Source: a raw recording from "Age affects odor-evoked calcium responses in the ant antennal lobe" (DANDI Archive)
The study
The authors image the antennal lobe of living clonal raider ants (Ooceraea biroi) during odour stimulation, and ask whether odour coding differs between young, nurse-like ants (about two weeks old) and older, forager-like ants (about two months old). The collection covers five general odorants, two alarm pheromones and the paraffin oil solvent, with odours at 3% or 48%.

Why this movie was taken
It is one of many trials, from an 18-day-old worker given 48% isopropanol, a general odorant, triggered from 2.4 to 7.4 s. GCaMP6s in Orco-positive olfactory sensory neurons reports calcium in their axons in the glomeruli (two-photon). Right antennal lobe; up is lateral, right anterior, though the picture may be rotated or mirrored. Top row: mean of 4 planes 25-70 µm deep; bottom: mean of 4 planes 85-130 µm deep. Left: fluorescence, contrast set separately per row; right: dF/F against the first 3 volumes (dark grey none, brighter a rise, black a fall). 40 volumes, 1.21 s apart, 0-47.18 s; 0.385 µm pixels. Only 8 of 33 planes are used, so other glomeruli are missed. Planes are aligned in x and y only; depth motion and bleaching are uncorrected and can cause mottling or dimming.

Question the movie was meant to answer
Does calcium in the glomeruli change when isopropanol is given, and if so where, when and for how long?

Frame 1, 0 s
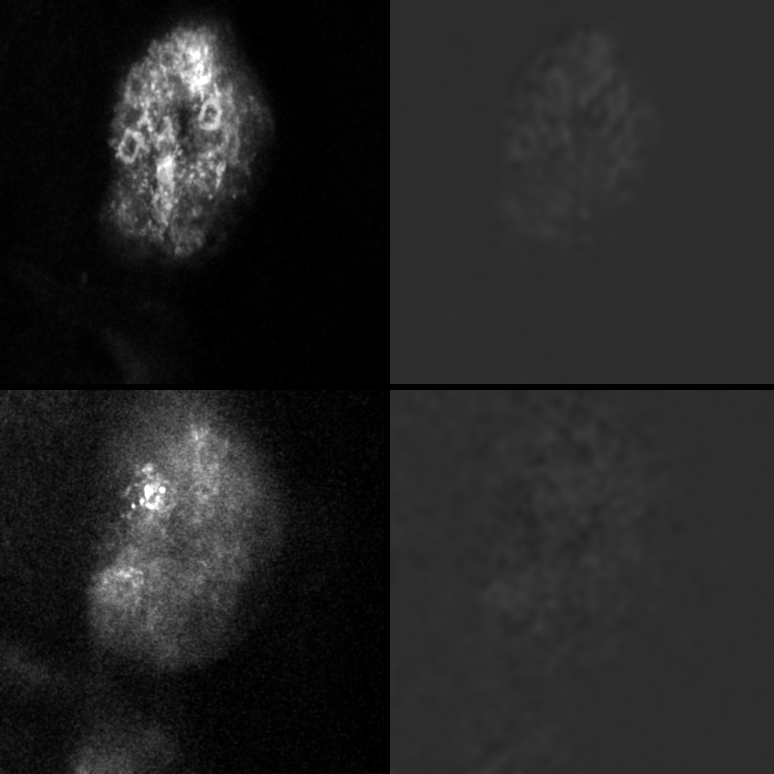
The antennal lobe is at rest, before any odour, and its sensory axons show only the resting GCaMP6s signal. These axons belong to Orco-positive olfactory sensory neurons, whose cell bodies lie in the antenna. In insects generally, neurons expressing the same odorant receptor converge on one glomerulus, where they synapse with projection neurons and local interneurons. An odorant that opens the receptor-Orco channel drives spikes down the axon, calcium enters the terminals, and GCaMP6s brightens, so each odour should be read as a set of active glomeruli.

In the shallower planes the axons fill a compact, oval cluster of glomeruli. Several appear as bright rims around darker cores, probably because the terminals concentrate in each glomerulus's outer layer. The deeper planes look hazier, likely from light scatter, with one cluster of intense puncta and a brighter patch toward the opposite end of the lobe. Resting brightness reflects axon density and indicator level as well as calcium, so it does not identify active glomeruli.

dF/F is nearly flat, with faint mottling that fits noise or slight movement, as expected in a baseline volume. Isopropanol, from 2.4 s, will test which of these glomeruli, few or many, are excited, and for how long.

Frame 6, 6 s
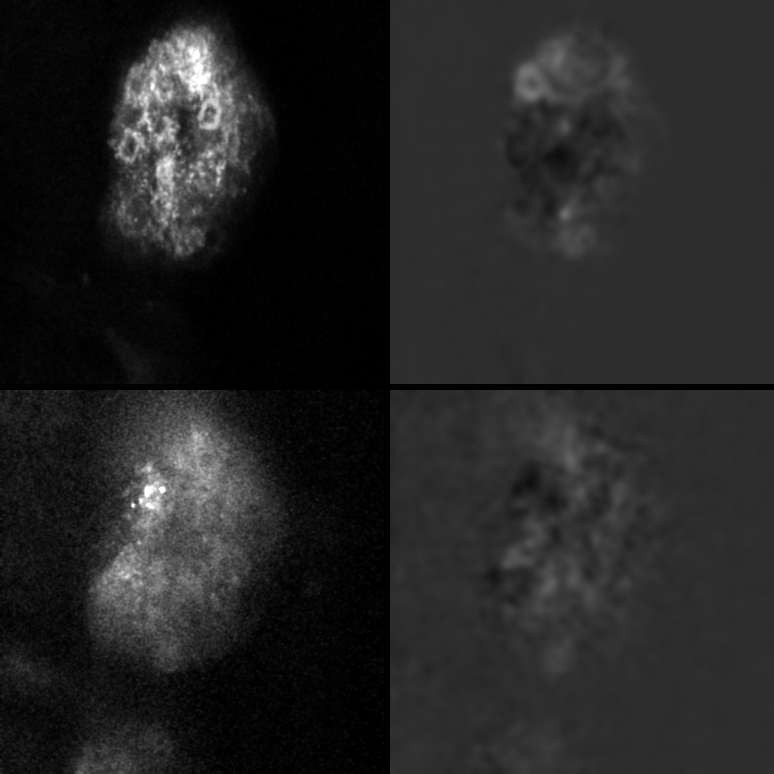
Isopropanol is now exciting the sensory axons of a limited set of glomeruli. In the shallower planes, calcium has risen most in a group at the nominally lateral end of the lobe, by about 15% on average, with a smaller rise at the opposite end and in one small central spot. The rises appear at about 5 s and mostly strengthen by 6 s; at about 4 s there was still no clear response. Part of that lag after the 2.4 s trigger is probably odour travel to the antenna. One responder brightens as a ring, its rim more than its core, supporting the idea that sensory terminals lie mainly in the outer layer.

Between these groups, most axons are no dimmer than they already were at 4 s, before the response; only a small central area darkens further. GABAergic local neurons can inhibit sensory terminals in flies (PMC4994068), but early dimming points to bleaching or depth motion too.

In the deeper planes, calcium probably rises as well: the lateral end, strips through the middle and the opposite end brighten from 5 s, in step with the shallow response, by about 7 to 13% at 6 s. Falls at the resting puncta and the brighter patch interrupt this pattern and suggest a focus shift on top of it.

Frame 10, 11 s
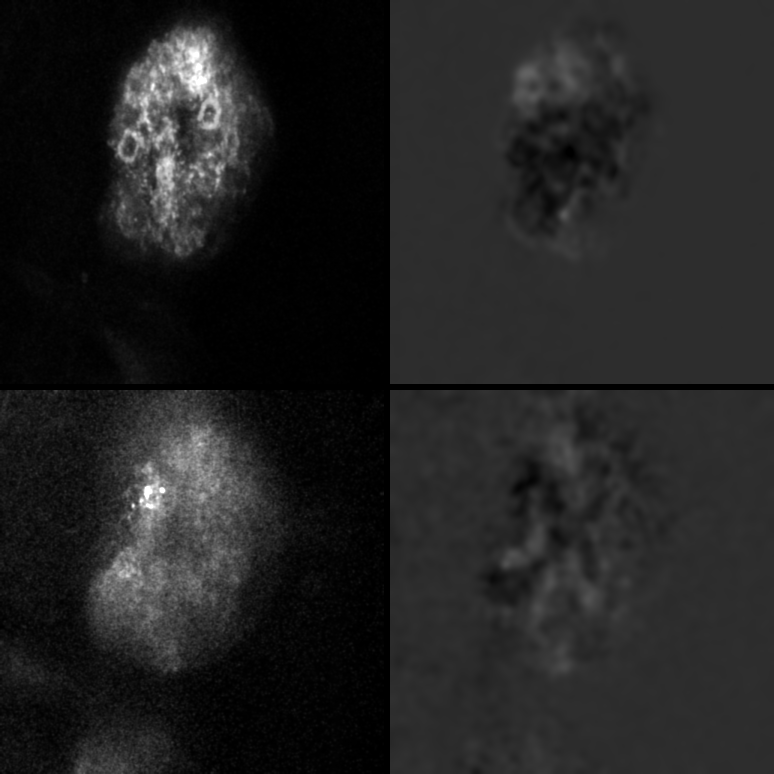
The sensory axons hold their isopropanol response through the end of the pulse, then begin to recover. In the shallower planes, calcium in the lateral group peaks at about 18% at 7 s, stays high at 8 s and falls to about 8% by 11 s. The ring-shaped responder has lost about half of its peak but is still plainly a ring, and a second, weaker ring now shows beside it. The response at the opposite end holds to 10 s, then drops sharply. These groups outlast valve closure at 7.4 s, probably because odour clears gradually and both calcium and GCaMP6s decay slowly.

Between them, the fall deepens and spreads toward one flank even as excitation wanes. Local GABAergic inhibition that tracked sensory drive should be easing by now, so continued darkening makes bleaching or depth drift more likely contributors, although prolonged inhibition cannot be excluded. Either would also exaggerate the apparent recovery.

The deeper axons also peak at about 7 to 8 s, by up to about 18% at the lateral end, and are declining by 11 s. That shared rise and decay fits a weak odour response better than a lasting focus shift. The falls at the puncta and bright patch do not recover with it, so some drift is probably present too.

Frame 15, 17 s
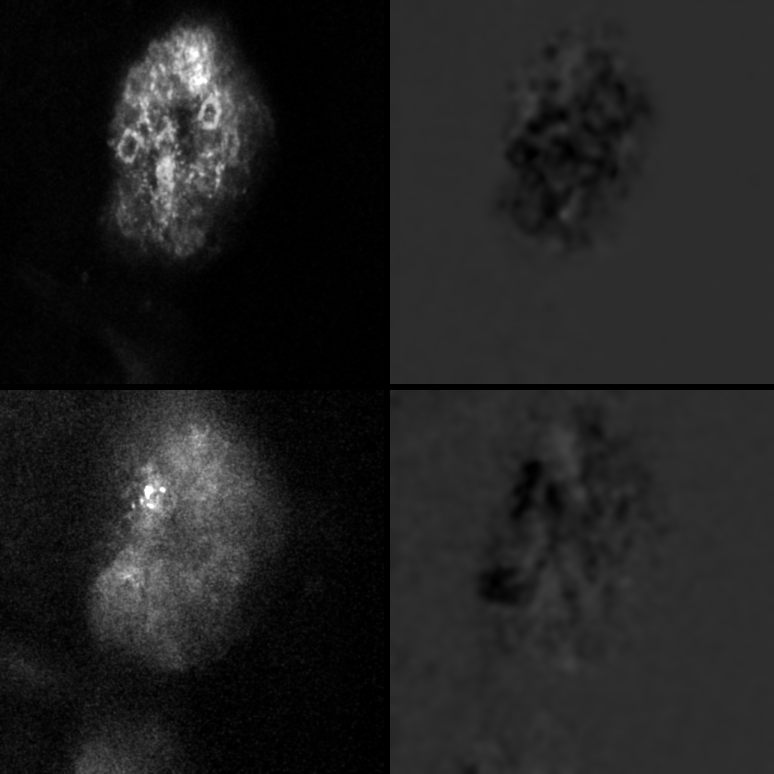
The sensory axons approach full recovery from isopropanol over this interval. In the shallower planes, the opposite end is back near baseline first, by 12 to 13 s, apart from a narrow streak beside it that fades more slowly. The lateral group is still above baseline at 12 s, weak and patchy at 13 to 15 s, and no longer above it by 16 to 17 s; the ring-shaped responder, which rose most, reaches baseline at about 16 s. Visible excitation therefore lasts roughly 10 s, outliving the pulse by several seconds. This gradual decay fits receptor drive ending as odour clears, followed by calcium extrusion and slow GCaMP6s unbinding.

The fall now reaches the formerly excited lateral end, while the central trough grows only slightly deeper. Such general dimming long after the odour fits bleaching or depth drift better than glomerulus-specific inhibition. It also makes the decay look faster than it was: the lateral glomeruli still stand out as paler than their surroundings at 17 s, so a weak tail probably persists.

In the deeper planes, the rises fade over the same seconds, nearing baseline by about 16 to 17 s, while the falls near the puncta and brighter patch keep darkening. The parallel decay supports a real but weak deep response laid over a slow drift.

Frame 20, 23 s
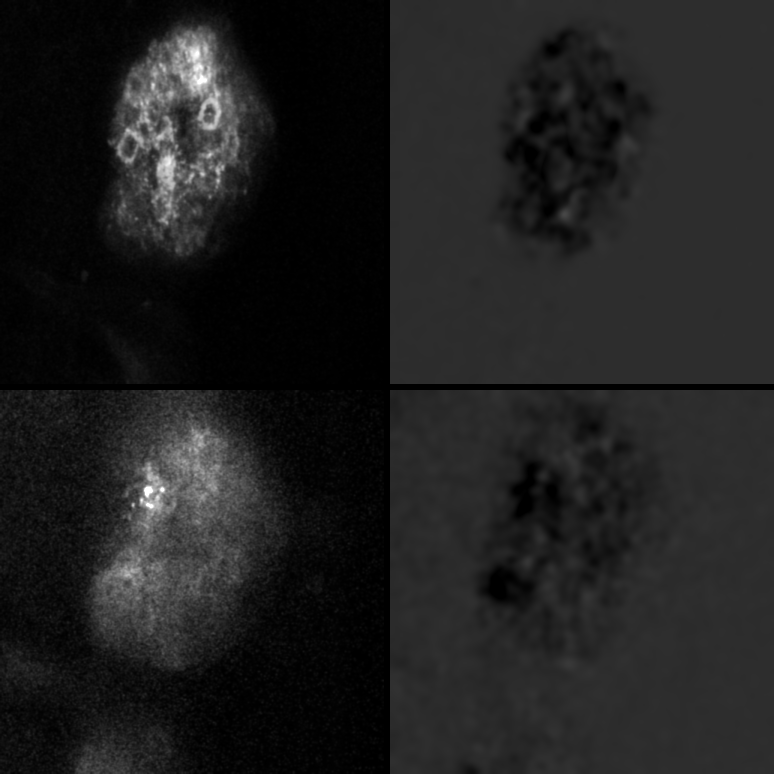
The sensory axons stay quiet after recovering from isopropanol: no glomerular group brightens again in these planes, so there is no sign of a delayed or rebound response about 10 to 16 s after the pulse ended. The shallower glomeruli, including the ring-shaped ones, keep their resting structure, while their signal sits below baseline over most of the lobe and looks somewhat lower by 22 to 23 s. Because this dimming now covers formerly excited and unexcited glomeruli alike, including the lateral end, bleaching or depth drift remains the likeliest cause. A general fall in resting calcium cannot be ruled out.

In the deeper planes, the faint relative rise at the lateral end fades by 23 s, which is probably the last of the decaying odour response, while the falls beside the puncta and brighter patch stay in place. The fall at the patch eases around 18 to 19 s and then returns, which steady bleaching alone would not produce; small depth movements probably contribute.

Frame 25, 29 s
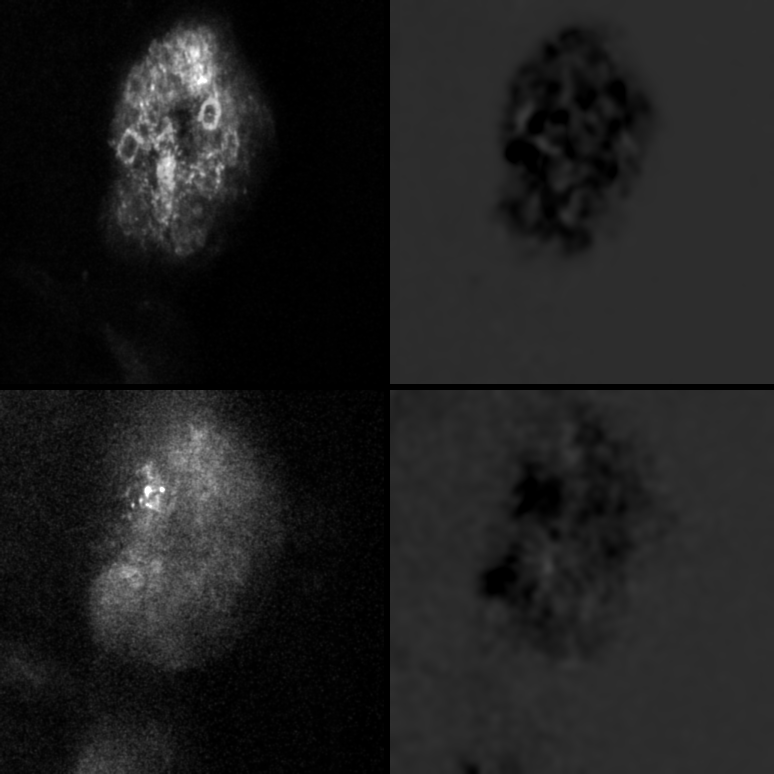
The sensory axons remain unexcited, with no glomerular group brightening as a unit some 16 to 22 s after isopropanol ended, so the odour response still looks like a single transient.

The shallower glomeruli keep their resting architecture but sit below baseline. Their deficit deepens at 25 s, eases by 28 s and deepens again at 29 s. Bleaching alone would not reverse like this, so small depth movements probably add to it. At 29 s the ringed glomerulus on one flank is strongly dark, with thin paler edges nearby, which fits displaced terminals better than inhibition of that glomerulus.

In the deeper planes, the bright patch now shows a faint ring-like outline, as if a different level of a glomerulus had entered the sampled depth. A small, weak rise beside it at 29 s is probably part of that shift. Spontaneous calcium activity is possible, but one faint spot is not enough to support it.

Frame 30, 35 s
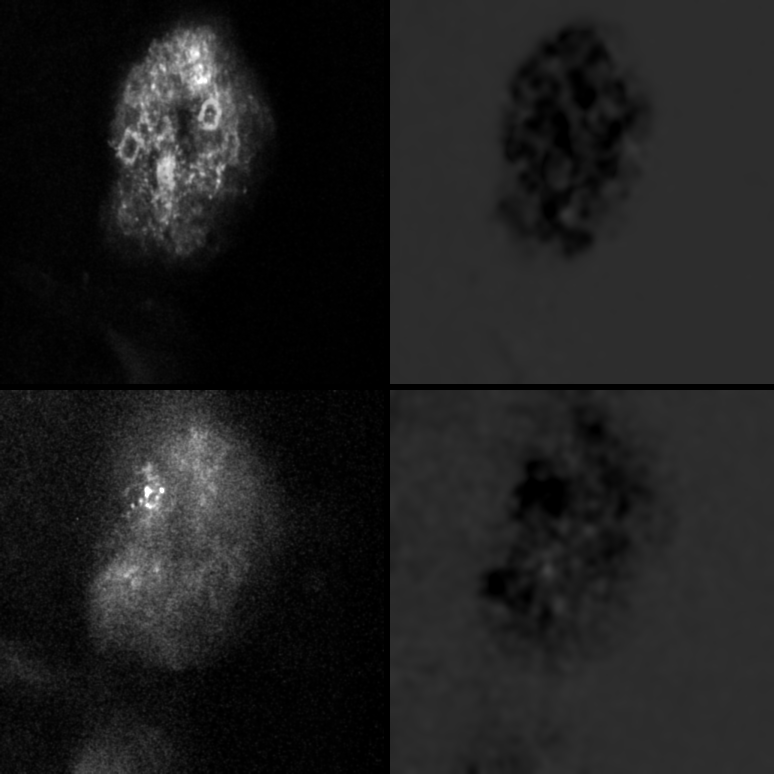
The sensory axons remain quiet through about 28 s after isopropanol ended, and no whole glomerulus in either depth range brightens as a unit.

In the shallower planes, the ringed glomerulus that was strongly dark at 29 s has largely rejoined the general deficit by 30 s. Its terminals keep their ring shape, so this one-volume dip fits a brief movement better than lasting inhibition. The whole lobe still sits below baseline and looks somewhat darker again by 34 to 35 s, probably from bleaching plus depth drift, though lower resting calcium remains possible.

In the deeper planes, the weak rise beside the bright patch is a spot about 5 µm across that peaks at about 30 s and then fades gradually through 35 s while its surroundings barely change. That abrupt rise and slower decay could be a spontaneous calcium transient in a few axons. Displaced tissue is an equally good candidate, because the spot appeared during the shallow dip and a neighbouring area toward the patch darkened at the same time. The patch's ring-like outline is less distinct by 35 s and the fall beside it waxes and wanes, again suggesting changing focus.

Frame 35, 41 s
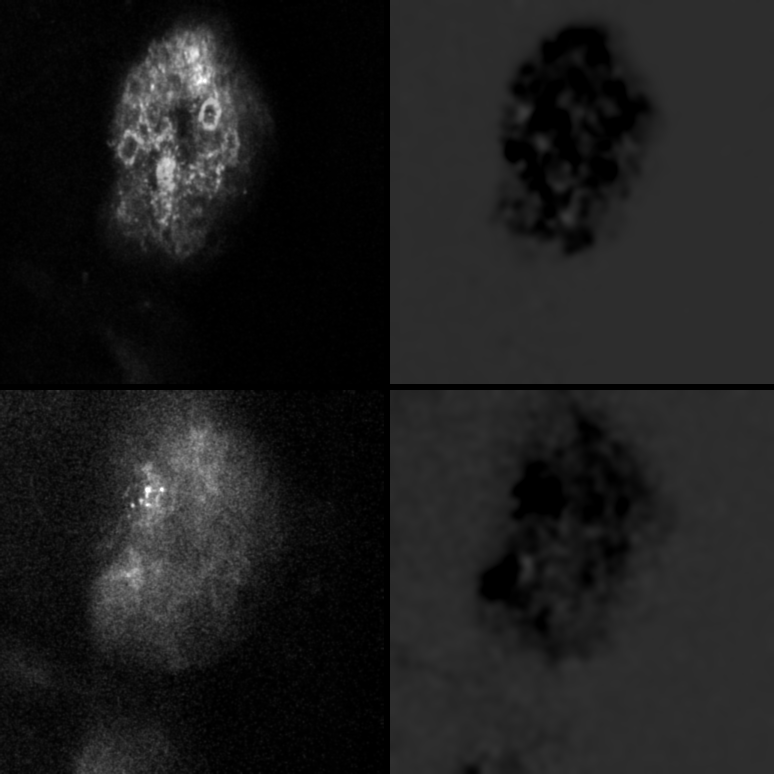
The sensory axons still show no renewed excitation about 28 to 34 s after isopropanol ended: no glomerulus in either depth range brightens as a unit, so the early transient remains the only clear odour response.

In the shallower planes, the general deficit deepens at 38 s, partly eases by 39 to 40 s, then becomes strongest so far at 41 s. The ringed glomerulus on one flank darkens again with the rest while its terminals keep their ring shape. This recurrence favours repeated small depth movements, perhaps from the ant's own motion, on top of bleaching, although a slow fall in resting calcium remains possible.

In the deeper planes, the fall at the bright patch grows at 36 s, shrinks at 38 to 39 s and grows again by 41 s. The small spot that peaked at 30 s has nearly faded by 36 s, flickers at 39 s and is gone by 41 s. A separate weak rise, about 8 µm nearer the patch, shows from 38 s and borders the patch's fall at 41 s. Because this second rise sits where the signal was low while the first was bright, moving tissue could explain both, and neither establishes spontaneous activity.

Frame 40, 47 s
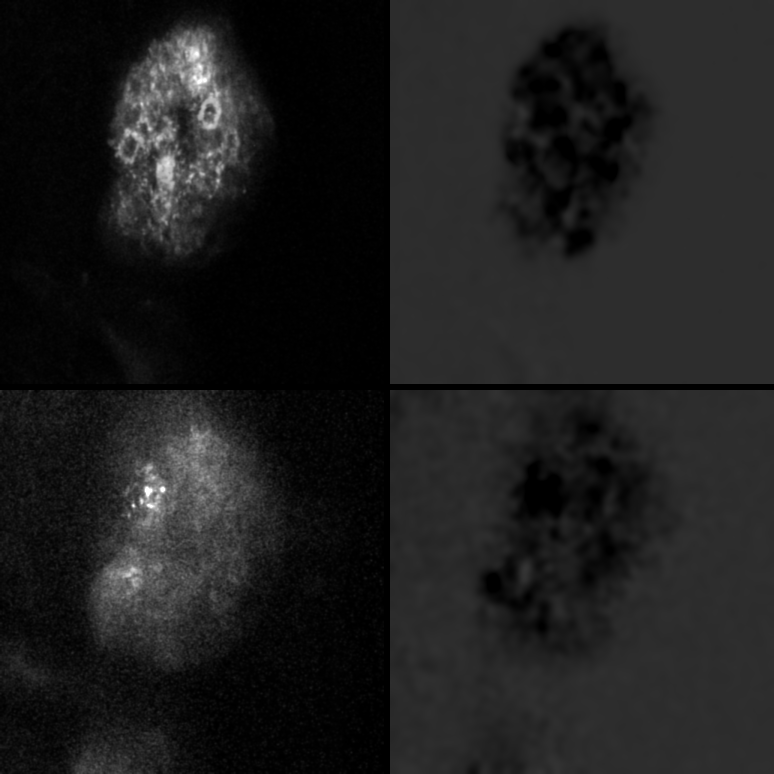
The sensory axons stay unexcited to the end of the recording, about 40 s after isopropanol ended, with no glomerulus brightening as a unit in either depth range.

The shallow deficit eases sharply at 42 s, returns by 46 s and eases again at 47 s. The fall at the deep bright patch shrinks and grows at nearly the same times. Shared swings across both depths, within one or two volumes, fit the brain moving slightly in depth better than inhibition of particular glomeruli. The weak rise beside the patch holds its place here and is clearest at 42 s, when the fall shrinks, so it too probably reflects displaced tissue. The part of the deficit that never recovers, about 18% of the shallow signal, could be bleaching, lasting drift or lower resting calcium.

In these planes, then, isopropanol evoked one transient from about 5 s to 15 s: strongest in a limited set of shallow glomeruli, mainly lateral, and accompanied by a weaker rise in deeper axons with the same timing. Which deep glomeruli responded cannot be resolved through the haze and drift, and true inhibition remains unproven from this single trial.

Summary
Orco-positive sensory neurons carry odour signals from the antenna to the antennal lobe, where, in insects generally, neurons sharing a receptor converge on one glomerulus. GCaMP6s reports calcium in their axons there. At 0 s the axons were at rest, and several shallow glomeruli appeared as bright rims around darker cores. After the 2.4 s trigger, calcium rose by about 5 s in a nominally lateral group of shallow glomeruli, and more weakly at the opposite end. The lateral group peaked at about 18%, and its strongest, ring-shaped member at about 34%. The lateral response stayed high to about 8 s, was declining by 10-11 s and was no longer above baseline by 16-17 s. Deeper axons brightened more weakly and diffusely, peaking at 7-8 s and fading in parallel. Outlasting the 7.4 s valve closure probably reflects slow odour clearance plus slow calcium and indicator decay. The axons showed no second odour response through 47 s. Mild dimming had begun by 4 s, before the response; it deepened from about 8 s and then spread over most of the lobe. Later swings shared by both depths suggest depth movement, with bleaching probably adding a lasting loss.

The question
Largely answered for these planes. Calcium rises in a limited set of shallow glomeruli, mainly lateral, from about 5 s to 13-15 s. The 6 s volume shows the rise, the 11 s frame shows the lateral group still elevated during decay, and 23, 35 and 47 s show no renewed response. The end time is approximate because dimming hides a weak tail, perhaps to about 20 s. Deep excitation is likely: the rise matches the shallow one in timing, lies partly beneath shallow regions that did not brighten, and is far stronger in another isopropanol trial from this ant. Which deep glomeruli respond is unresolved. Decreases cannot be read as inhibition. The shallow pattern closely recurs in that second trial but only partly matches this ant's early 3-hexanone response, so airflow alone is an unlikely cause. No paraffin oil trial was compared, and unsampled planes may hold other responders.

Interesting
1. Sensory terminals seem concentrated in the rims of some glomeruli, and one responder rose about 35% in its rim but 11% in its core. In hornets, sensory axons likewise end in the glomerulus's outer rim (PMC5469875). Synaptic input may be confined to that layer. I am fairly confident of the rims, less of the synapses. Co-labelling presynaptic sites and projection-neuron dendrites would test this.

2. A small central area fell further than the slow drift during the response and eased back toward it by about 18 s, while the wider central fall followed the drift. Local neurons could be suppressing sensory terminals there, but confidence is low because dimming began before the response and a comparable dip beyond drift was not found in this ant's other isopropanol trial. Solvent trials, a calcium-independent reference fluorophore and GABA-receptor blockers could separate inhibition from artefact.

3. At about 29-30 s, long after the odour, a deep spot about 5 µm across brightened abruptly and faded over several seconds. It could be spontaneous activity in a few axons or tissue shifting into focus, since a neighbouring area darkened at once; I cannot tell which. Following it through every plane, with a reference fluorophore, would decide.

